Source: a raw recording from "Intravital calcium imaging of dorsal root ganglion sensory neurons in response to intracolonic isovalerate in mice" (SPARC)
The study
The authors image the intact L6 dorsal root ganglion, exposed by laminectomy, in isoflurane-anaesthetised NaV1.8-GCaMP6s mice aged 10-30 weeks (22 males, 16 females). The spine is held in a stereotactic frame under a confocal microscope. Isovalerate (200 μM) is given through a rectal catheter; a separate group receives alosetron, a 5-HT3 receptor antagonist, 10 minutes beforehand.

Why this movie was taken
It is one of many recordings collected to compare neuronal activity at baseline and after isovalerate, with and without alosetron, in both sexes. This mouse is in the isovalerate group without alosetron. Grey is GCaMP6s in NaV1.8 neurons, brighter when calcium rises. Single panel, 375 frames from 0 to about 380 s (about 1 frame per second), 1.66 µm per pixel (field about 850 µm wide). Frames are lightly smoothed, gamma 0.7, with one contrast for the whole movie; movement is not corrected. The enema time and the protocol step covered are not recorded, so the file may be baseline or after delivery. It was not chosen for what it shows and may be uneventful.

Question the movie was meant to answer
Does calcium activity in L6 sensory neurons change with intracolonic isovalerate, and if so in which cells and when?

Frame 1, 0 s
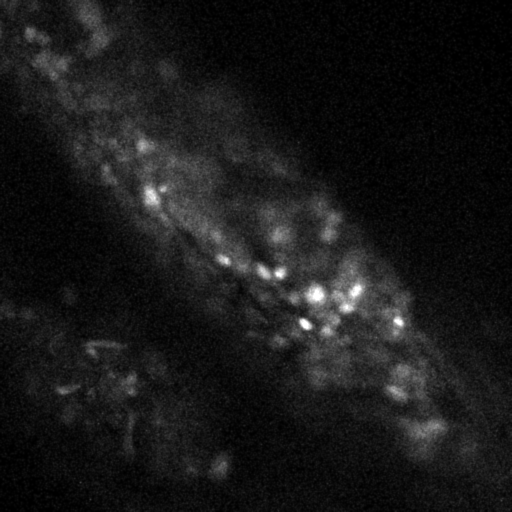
The L6 dorsal root ganglion houses the cell bodies of sensory neurons, each sending one axon branch to the periphery and another to the spinal cord. Some L6 neurons innervate the distal colon through the pelvic nerve, but in other work they are fewer than a tenth of the ganglion's neurons and spread sparsely through it [PMC6513768]; the rest serve skin, muscle or other viscera, so position alone cannot identify a colonic cell. NaV1.8 marks mostly nociceptors and other small- to medium-diameter afferents. When spikes invade their somata, voltage-gated channels admit calcium and GCaMP6s brightens, then decays over seconds.

The experiment probes a gut-to-nerve relay. In other work, isovalerate excites enterochromaffin cells through the receptor Olfr558 [PMC13257258], and these release serotonin onto 5-HT3 receptors on nearby afferent endings; alosetron would block that step, but this mouse did not receive it.

At this moment a minority of neurons stand out, mainly clustered toward one end of the elongated ganglion, with somata roughly 15-30 µm across, while many neighbours are dim or blurred by depth. The bright cells may be firing, may hold high resting calcium, or may simply express more sensor or lie in better focus; one frame cannot separate these. The thin strands outside the ganglion are possibly nerve fibres or autofluorescent tissue. This is therefore a reference state, not evidence of a response to isovalerate.

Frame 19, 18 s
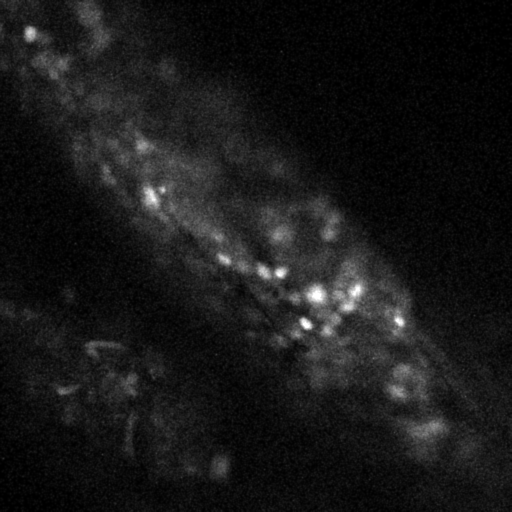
One neuron at the far end of the ganglion, away from the bright cluster, has just had a calcium transient. Its soma was at rest at 12 s, more than tripled in brightness by 15 s and is already fading at 18 s, while its neighbours stayed unchanged. A rise within about 3 s followed by a decline with a time constant near 4 s fits a short burst of spikes entering the soma, with GCaMP6s releasing calcium slowly as pumps and mitochondria clear it. Movement or a focus shift would have changed adjacent cells too. The same cell lost about 14% of its signal over the first 12 s; that may be the tail of an earlier burst, but steady neurons lost up to 10% as well, so bleaching could explain much of it.

The brightest neurons in the main cluster held nearly steady. That favours strong sensor expression, good focus or sustained high calcium over discrete bursts, though steady firing remains possible. A single active cell could be spontaneous or driven by any L6 target, so it does not indicate an isovalerate response.

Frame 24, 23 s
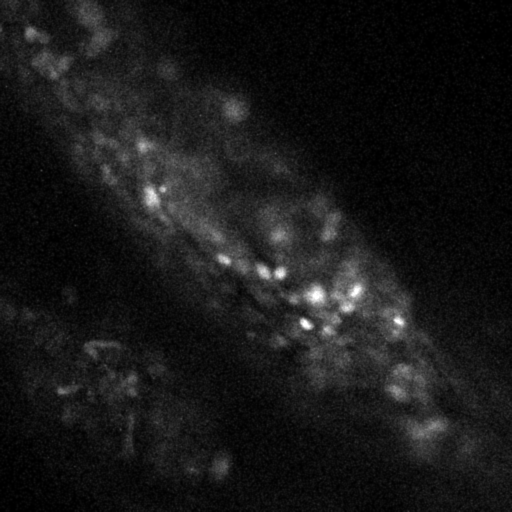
A second neuron, on the ganglion's margin and well away from the bright cluster, has now had a calcium rise. Its soma was lost in the background haze until about 21 s, stood out clearly at 22 s and peaks at 23 s. A rise completed within about 2 s fits spikes invading the soma and opening voltage-gated calcium channels. The glow is broad and soft-edged, so the cell probably lies below the focal plane and its true size is uncertain. A focus shift is a weaker explanation, because nearby neurons barely changed and the tissue moved by less than 1 µm.

The first neuron kept dimming from 18 to 23 s, which supports the earlier reading of a transient followed by slow calcium clearance. The two cells peaked several seconds apart, so they were not driven by one synchronous volley. Sparse, separate firing like this could be spontaneous, and the cells' targets are unknown. The main cluster remained steady.

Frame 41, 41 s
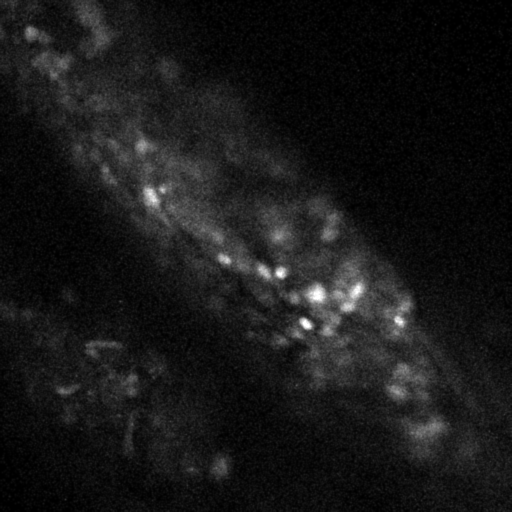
The far-end neuron has fired again. Its soma was dim at 26-29 s, at its peak by 31-33 s and fading from 35 to 41 s, while its neighbours changed little. This is the same cell that peaked near 15 s, and the repeat strengthens the reading of burst firing followed by slow calcium clearance. Two peaks about 16 s apart hint at recurrent discharge, perhaps spontaneous or driven by a slowly cycling input, but rhythm is unproven.

The margin neuron has recovered: its glow was much weaker at 26 s and lost in haze by about 30 s. That confirms a brief transient, with no second one here.

A third neuron is now firing. A small soma beside a bright one at the outer edge of the main cluster starts to brighten at 40 s and has more than doubled by 41 s. The bright soma next to it stays level and the tissue does not move, so calcium entry into a separate cell is the best reading. The brightest cells of the cluster stayed steady, giving no sign of a population response.

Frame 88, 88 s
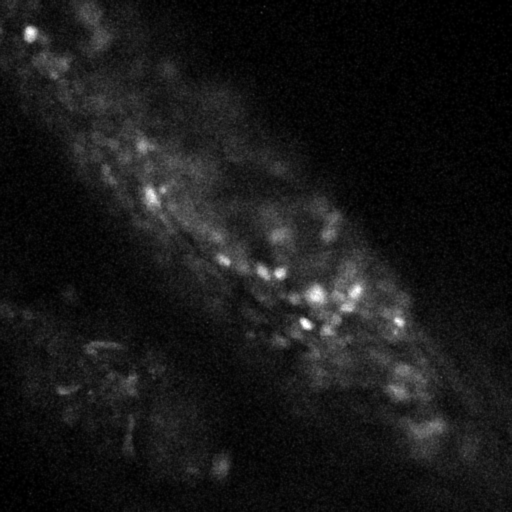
The far-end neuron keeps discharging in separate bursts. It jumps at about 50, 66 and 86 s, each time peaking within about 2 s and sinking back to rest over the next 10 s or so, while adjacent cells barely change; at 88 s it has just passed its peak. With the peaks near 15 and 32 s, the gaps run from 15 to 20 s, so firing is clearly recurrent but not strictly regular. Each dim phase shows that calcium clearance catches up before the next burst. The driver is probably either an intrinsic membrane oscillation or a slowly cycling input, such as contraction of a pelvic organ, but neither can be identified here.

The outer-edge neuron peaked at 42 s and was back to rest by about 49 s, so it fired one brief burst. At the cluster's lower edge, a soma touching a very bright cell brightened near 48-53, 64 and 75-80 s and faded between, while the bright cell stayed level; this slower, smaller fluctuation is probably irregular low-rate firing. A faint neighbour of that soma had a weak transient at 65-67 s. The brightest neurons hold steady. Firing confined to a few cells, one of them active from the start, does not indicate an isovalerate response.

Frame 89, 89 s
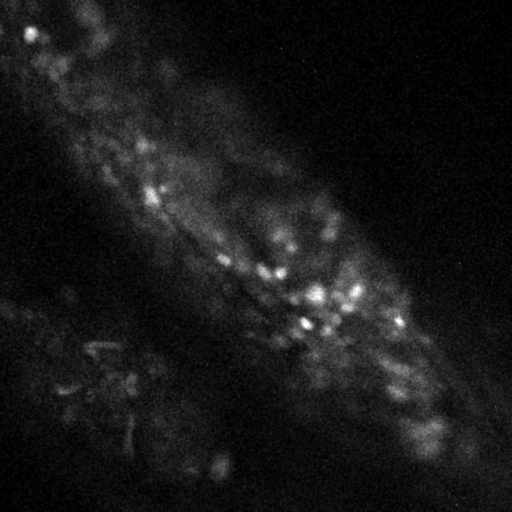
At least five neurons have just fired together. Within this single frame, calcium rises in a small neuron just above the main cluster, in several dim somata beyond it and in the lower part of a deep patch at that end of the ganglion, roughly doubling to tripling the signal in three of them. A sixth soma brightens more weakly. What looks like a streak beside a rounded glow is a separate neuron lighting up next to a steady one. Movement is a poor explanation: the bright somata between them change by no more than about 6%, the strands outside the ganglion keep their outline, and the tissue shifts by less than 1 µm.

The responding cells are spread over about 400 µm, so they are not one tight clump of neighbours, yet they all lie in the half of the ganglion with the bright cluster. Simultaneous onset therefore suggests a shared peripheral input, such as a contraction or gas movement in the bowel, a bladder contraction or a muscle twitch. A stimulus from the enema is also possible, but nothing here records one. In other work, clustered firing triggered by vessel movement occurred in nerve-injured ganglia and not in uninjured ones [PMC12140901], which makes that cause less likely.

The far-end neuron began its burst 2-3 s earlier on its usual cycle, so it probably is not part of this event.

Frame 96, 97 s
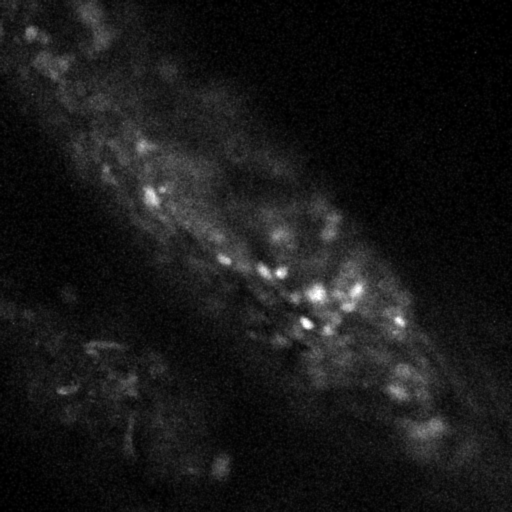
The neurons that fired together at 89 s are clearing their calcium. Most peak by 90 s and fade stepwise: the small neuron above the main cluster is below a quarter of its peak by 94 s, the dim soma beyond the cluster is almost lost by 93 s, and the lower part of the deep patch is near rest by about 96 s. Two weaker somata peak a second or two later, at 91-92 s, then fade too. Decay in place over a few seconds, while the bright somata nearby hold steady, is what calcium pumping and GCaMP6s release produce, and it rules out a passing displacement.

The event was a single volley with no second wave up to 97 s. A brief shared stimulus therefore fits better than a sustained one, though which organ supplied it is unknown. The lower-edge neuron was also modestly raised from 89 to 94 s, which may be coincidence because it fluctuates often.

The far-end neuron stayed bright through about 90 s and is near its resting level by 97 s. One brief volley without lasting recruitment could reflect gut activity, but it does not by itself show an isovalerate response.

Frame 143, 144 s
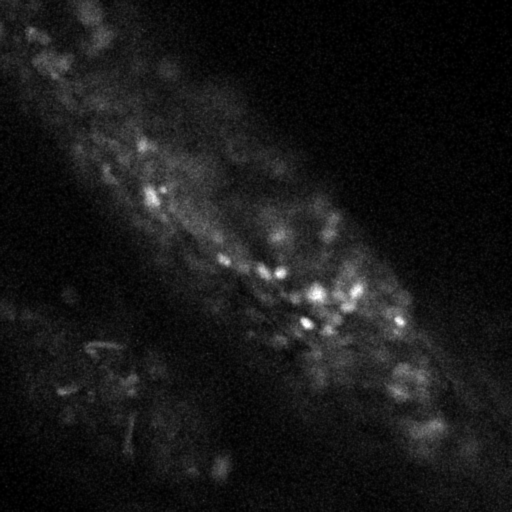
The far-end neuron keeps cycling between firing and recovery. It bursts at about 105 s and again at 124-126 s, returning to rest by 118 and 138 s, while adjacent cells change little. Peaks near 87, 106 and 126 s are about 18 and 20 s apart, so discharge is recurrent and only loosely regular. Because it has fired this way since the start, it is probably ongoing activity, with its target and driver still unknown.

The margin neuron fires a second brief, isolated transient: its soft, round glow rises from 102 s, peaks at 104 s and is nearly gone by 110 s. That is about 80 s after its first.

The lower-edge neuron shows a longer rise, from about 115 s to a peak near 121 s, and is back at rest by about 134 s. The touching bright cell and the tissue position stay constant, so this is probably sustained low-rate firing and not movement. The outer-edge neuron gives a small transient at 125 s. None of the cells that fired together at 89 s repeats, so that volley has not started a wider recruitment.

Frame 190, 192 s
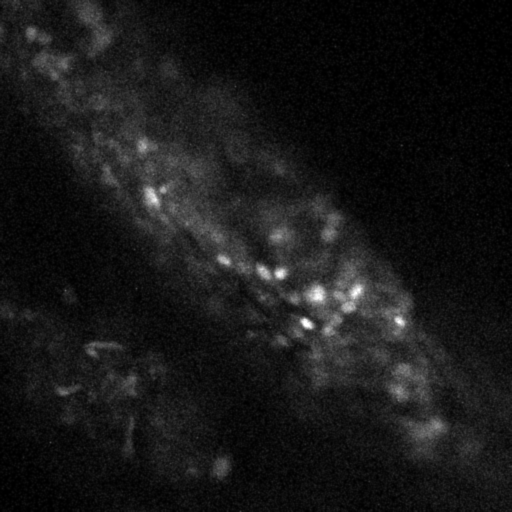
The far-end neuron is still firing in recurrent bursts, with calcium cleared between them. Bursts peak at 147, 166 and 182 s, about 16-21 s apart and in line with its earlier pace. The pattern has lasted more than three minutes without escalation, which favours ongoing discharge over a new response to isovalerate.

Scattered neurons elsewhere fire single or double bursts. The outer-edge neuron, active at 42 s, peaks again at 148 s with about the same amplitude. The faint neighbour of the lower-edge cell has a strong transient at 167 s. Two dim somata in the middle stretch of the ganglion, away from the bright cluster, brighten from 169 s, and one of them fires again at 174 s. Their onsets fall within a few seconds of each other but not in one frame, so this is looser than the volley at 89 s and may be chance.

The lower-edge neuron is quiet from 145 to about 160 s, then fluctuates at a modest level to 192 s. The brightest cells stay steady and the margin neuron does not fire. Activity is spread over more cells than before, but each event is brief and local.

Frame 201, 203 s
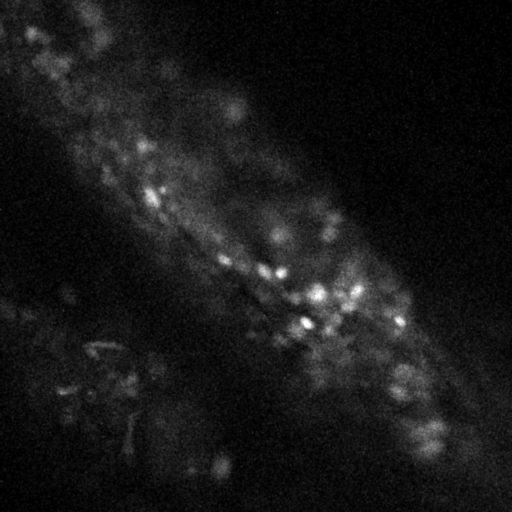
Several scattered neurons have fired within a few seconds. In the deep patch beyond the main cluster, the lower soma jumps at 200 s and steps up again by 202-203 s; it is the same cell that joined the volley at 89 s. The margin neuron's soft, round glow returns at 203 s, its third transient. Beside the lower-edge neuron, a second, more diffuse soma brightens from 201 s and is near its peak at 203 s. Bright somata nearby stay level, so spike-driven calcium entry fits better than movement. The deep cell's second step, the margin cell and the diffuse soma rise within about 2 s, which could reflect shared input. But the margin neuron has fired twice without the deep one, so chance is as likely.

The outer-edge neuron fired a double burst, with peaks at 193 and 195 s, and cleared it by 199-200 s.

The far-end neuron jumped at 195 s and is near rest by 203 s, about 14 s after its previous peak. The lower-edge neuron is also raised from 199 s. The other bright cells stayed steady, so there is no broad recruitment attributable to isovalerate.

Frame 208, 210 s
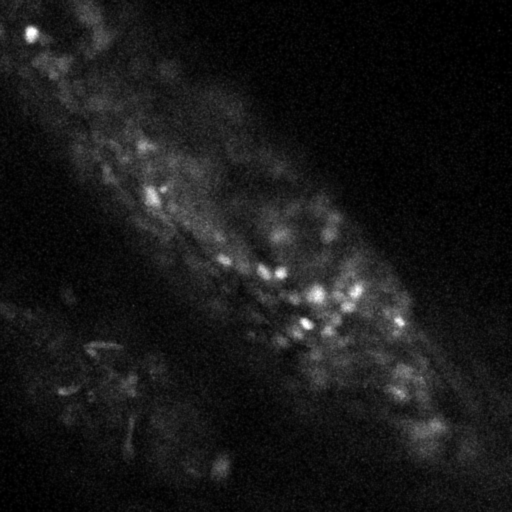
The margin neuron and the deep neuron beyond the main cluster are clearing calcium after their brief firing, but the deep cell fires once more on the way down. The margin cell's soft glow peaks at 204 s, weakens through 205-207 s and is nearly lost in haze by 209-210 s. The lower soma in the deep patch falls to about a quarter of its peak by 206 s, rises slightly at 207-208 s and then fades, while its upper companion stays level. Gradual local loss supports spike-driven transients in both cells over movement. Their different endings weaken the idea of a single shared input.

The far-end neuron has started another burst. It is at rest from 204 to 207 s, jumps by 209 s and is at its peak at 210 s, about 14 s after the last one. Its gaps have shortened from about 21 s to 14 s over the last five bursts, so its discharge may be quickening, but earlier gaps varied just as much.

The brightest cluster cells stay steady, so these events remain confined to scattered cells and cannot be tied to isovalerate.

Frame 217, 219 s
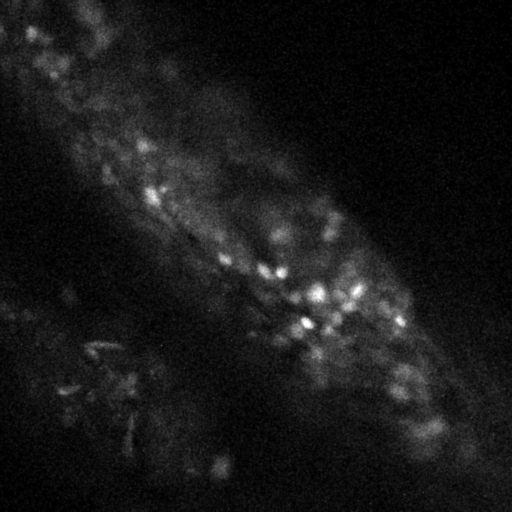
Two more neurons have fired, stepping up twice in the same seconds. A dim soma just below the main cluster and another beside the bright soma on its outer edge both brighten at 214 s. The first sags briefly, the second fades almost to rest, and both rise again at 218-219 s, when each is at its brightest so far. The diffuse soma beside the lower-edge neuron also rises from about 214 s. Steps of one or two frames in separate cells fit spike bursts, and the tissue moves by less than 1 µm, so a depth shift is unlikely. Rising twice together in cells tens of micrometres apart hints at a shared input, perhaps from one peripheral organ, though two coincidences in two cells are thin evidence.

The far-end neuron is clearing calcium after the burst that began at 208-209 s. Its soma stays near its peak through 211 s, dims from 213 s and has lost most of the rise by 219 s, again a fast rise and slow decline. Ten seconds without another peak does not yet test whether its firing is quickening.

The brightest cluster cells hold steady, so there is still no broad recruitment.

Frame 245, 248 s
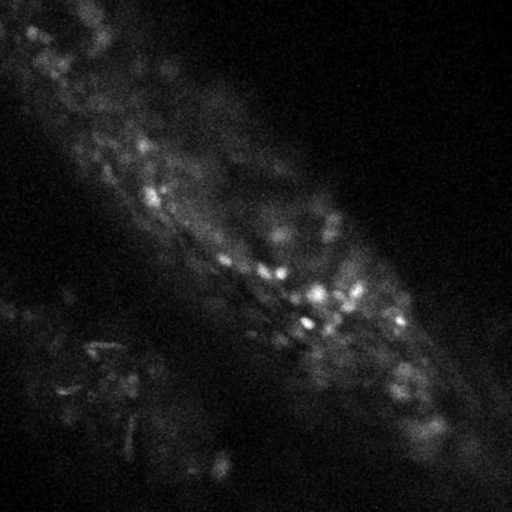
The neurons that stepped up together are recovering. The soma beside the bright outer-edge cell peaks at 220 s and is back at rest by about 226 s; the soma just below the cluster stays raised until about 223 s and is at rest by 228 s. Decay in place in both supports genuine calcium transients, the second one prolonged by repeated firing.

The far-end neuron has gone through another burst and recovery. It returns to rest by about 228 s, jumps at 234 s, peaks at 235 s and has faded again by 248 s. This burst comes 24 s after the previous one, its longest gap so far, so the suggestion that its discharge was quickening now looks wrong; irregular recurrent firing fits better.

The lower-edge neuron falls to rest by 223 s, then has a new rise from 234 s, holds it to about 240 s, flickers at 243-244 s and is at rest by 248 s, while the very bright cell touching it holds steady. This fits a spell of low-rate firing. A dim soma in the middle stretch, active at 170-174 s, fires a single brief transient at 245 s. The brightest cluster cells hold steady, so activity remains scattered and shows no recognisable isovalerate response.

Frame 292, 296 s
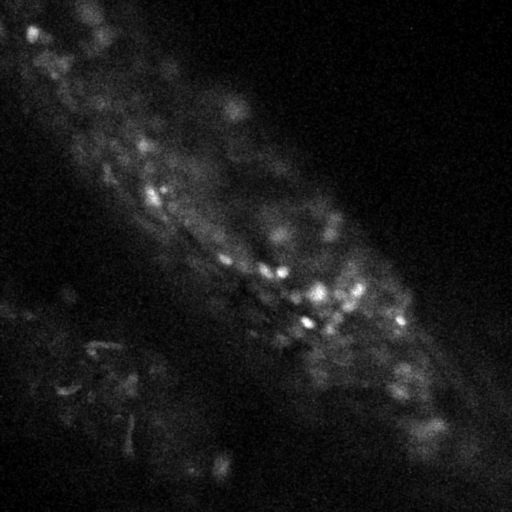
The margin neuron has fired again, its fourth transient. Its soft, round glow is absent until 293 s, rises within about 2 s and is at its peak at 295-296 s, while nearby somata hold their shape, so spike-driven calcium entry fits better than movement. Its events peak near 23, 104, 204 and 296 s, giving gaps of about 80-100 s with none in between. That hints at slow recurrent discharge, perhaps following a slowly cycling visceral input. The deep neuron that fired almost with it near 203 s shows no matching rise now, which weakens the idea of shared input.

That deep neuron fired on its own at 251-257 s, with two steps. The faint neighbour of the lower-edge cell fired again at 261-262 s. At nearly the same moment, a small soma close to the far-end neuron fired for the first time, at 262 s and more strongly at 265 s. The outer-edge neuron gave a small transient at 270 s.

The far-end neuron keeps bursting, with peaks at 254, 276 and 292 s, about 15-22 s apart, irregular and without escalation. The brightest cells stay steady. One cell is newly seen to fire, but there is no recruitment that can be attributed to isovalerate.

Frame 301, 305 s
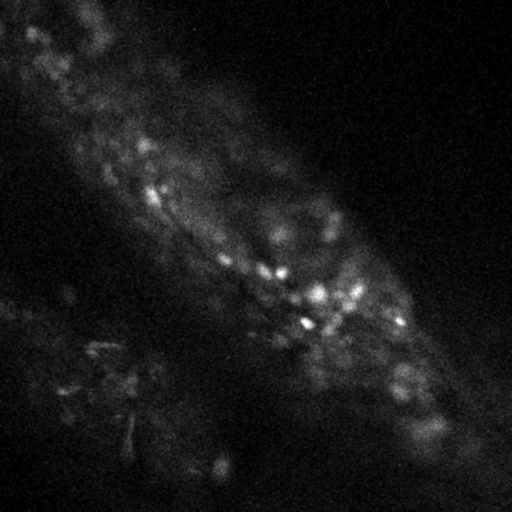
The margin neuron is clearing calcium after its fourth transient. Its soft glow is still clear at 297 s, weaker by 299 s and essentially lost in haze by 301-302 s, while the somata around it hold their brightness and shape. This local fade over about 5-6 s from the peak resembles its decline after 204 s, which supports a short burst of spikes over movement. Repeated full recovery suggests that its pumps and mitochondria cope easily with these isolated bursts, and all four transients have nearly the same size and time course, so each probably reflects a similar number of spikes.

The far-end neuron is also recovering, from its peak at 292 s through a partly faded level at 296 s to near rest by 305 s, with no new burst between. The two cells decline in overlapping seconds, but the far-end cell fires so often that such overlap is expected by chance and does not imply shared input.

The brightest cluster cells and the deep patch stay steady, so nothing new suggests an isovalerate response.

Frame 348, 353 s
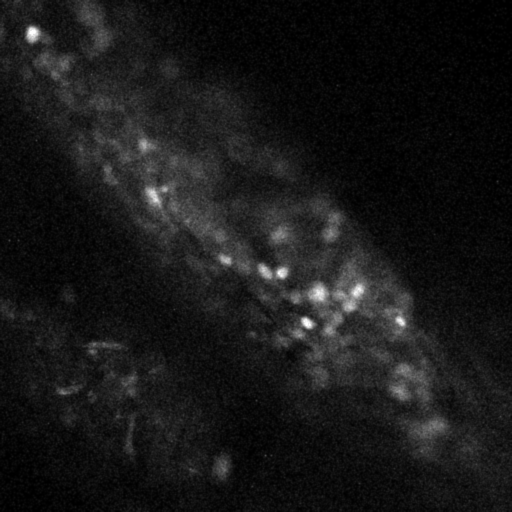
The lower-edge neuron enters its longest active spell. Its soma is at rest at 305 s, jumps at 310-311 s, stays raised through the 320s, climbs to a second peak at 335-340 s and falls back within about 6 s, reaching rest by 345 s; a small rise follows at 352 s. The very bright cell touching it holds steady throughout. A plateau of about 35 s with an abrupt end fits sustained low-rate firing that stops, and not depth drift.

The far-end neuron fires its closest bursts so far, at 312, 323 and 333 s, the one at 323 s only about half the usual size, and then pauses until 351 s. Intervals of 10-11 s followed by about 20 s show how irregular its discharge is. A smaller peak after a short gap could mean fewer spikes in that burst. Both neurons were active around 312 and 335 s, but their signals are uncorrelated over the recording, so chance overlap is more likely than shared input.

Other cells fire briefly: the faint neighbour of the lower-edge cell at 307-308 s, a soma midway along the ganglion's border at 322 s, and another in the middle stretch at 334-337 s. The margin neuron stays silent and the brightest cells stay steady, so there is still no population response attributable to isovalerate.

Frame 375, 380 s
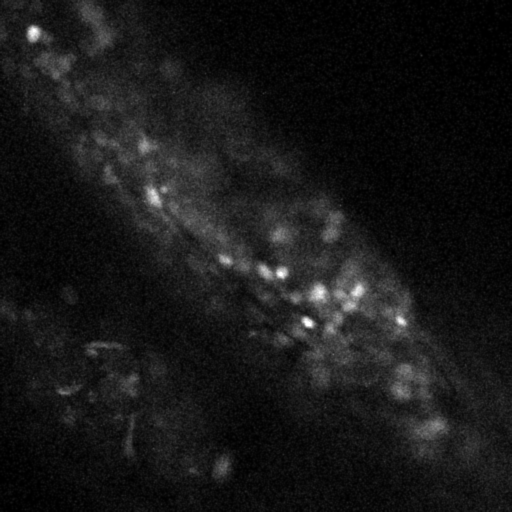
The far-end neuron completes one more recovery and fires again as the recording ends. The burst that began at 351 s stays near its peak until about 356 s and is back at rest by 368 s; the next starts at 373-374 s and is still high at 380 s, while adjacent cells hold steady. Both last bursts hold their peak for several seconds, where most earlier ones began to fall after 1-2 s, so the cell probably fired for longer each time. Their onsets are about 22 s apart, within its usual spread, so its pace has not changed lastingly.

The lower-edge neuron falls after its small rise at 352 s to its lowest level by about 362 s and stays quiet until 376 s, with only a slight recovery at the end. A soma near the outer edge beyond the cluster fires one brief transient at 355 s.

The margin neuron shows no transient, and the brightest cells stay steady. Over 380 s, about twenty scattered neurons fired at least once, most of them briefly, and the only clear group event was the volley at 89 s. With enema timing and cell targets unknown, this could be baseline activity or a weak response.

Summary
L6 dorsal root ganglion neurons carry signals from colon, skin, muscle and other viscera to the spinal cord. When spikes invade a soma, calcium enters through voltage-gated channels and GCaMP6s brightens, then fades as pumps and mitochondria clear it. Over 380 s, about twenty scattered NaV1.8 neurons did this visibly, most only a few times. A far-end neuron burst 21 times, with peaks near 15, 32, 52, 67, 87, 106, 126, 147, 166, 182, 196, 210, 235, 254, 276, 292, 312, 323, 333, 353 and 375 s. At 89 s at least five neurons spread over about 400 µm, in and beyond the main cluster, rose in the same frame and recovered over several seconds; one of them, in the deep patch, fired again near 200 and 252 s. A deep margin neuron fired near 23, 104, 204 and 296 s, and an outer-edge neuron mainly near 42, 148 and 193-195 s. A lower-edge neuron fluctuated throughout, with its longest active spell from 310 to 345 s. The brightest cluster neurons showed no bursts and lost about 5-30% of their signal overall, which fits strong sensor expression with some bleaching. The tissue drifted only about 3 µm.

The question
This movie does not answer whether isovalerate changes activity, because the enema time and protocol step are unrecorded and no before-and-after comparison is possible. It does answer which cells were active and when. The far-end neuron was bursting by 15 s and showed no lasting change in pace. The volley at 89 s is the one event that looks like a common stimulus, but it was brief, most of its cells never fired again, and nothing links it to the enema. The rest fits baseline activity, although a weak response, or one begun before recording, remains possible. The cells' targets are unknown, and without paired recordings or the alosetron group, 5-HT3 signalling cannot be judged.

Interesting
1. The volley at 89 s recruited at least five neurons within about 1 s, while bright cells between them stayed level. This much coincidence is very unlikely by chance, so confidence in synchrony is high. The cause is a guess: bowel or bladder contraction, a muscle twitch or an enema stimulus. Vessel-driven clustered firing is less likely, since in other work it was absent from uninjured ganglia [PMC12140901]. Recording pelvic organ pressure, limb muscle activity and enema time alongside imaging would separate these.

2. The far-end neuron bursts irregularly, every 10-24 s and on average every 18 s. It could have an intrinsic membrane oscillation, or follow bladder or bowel contractions. Recurrence is certain; the cause is a guess. Blocking conduction in the peripheral nerve during pressure recording would decide.

3. The margin neuron's four transients are 80-100 s apart and nearly identical in size, with none between. They might follow a slow visceral cycle, but three intervals are too few to prove a rhythm. A longer recording compared with colonic pressure, plus retrograde tracing for a colonic target, would test this.

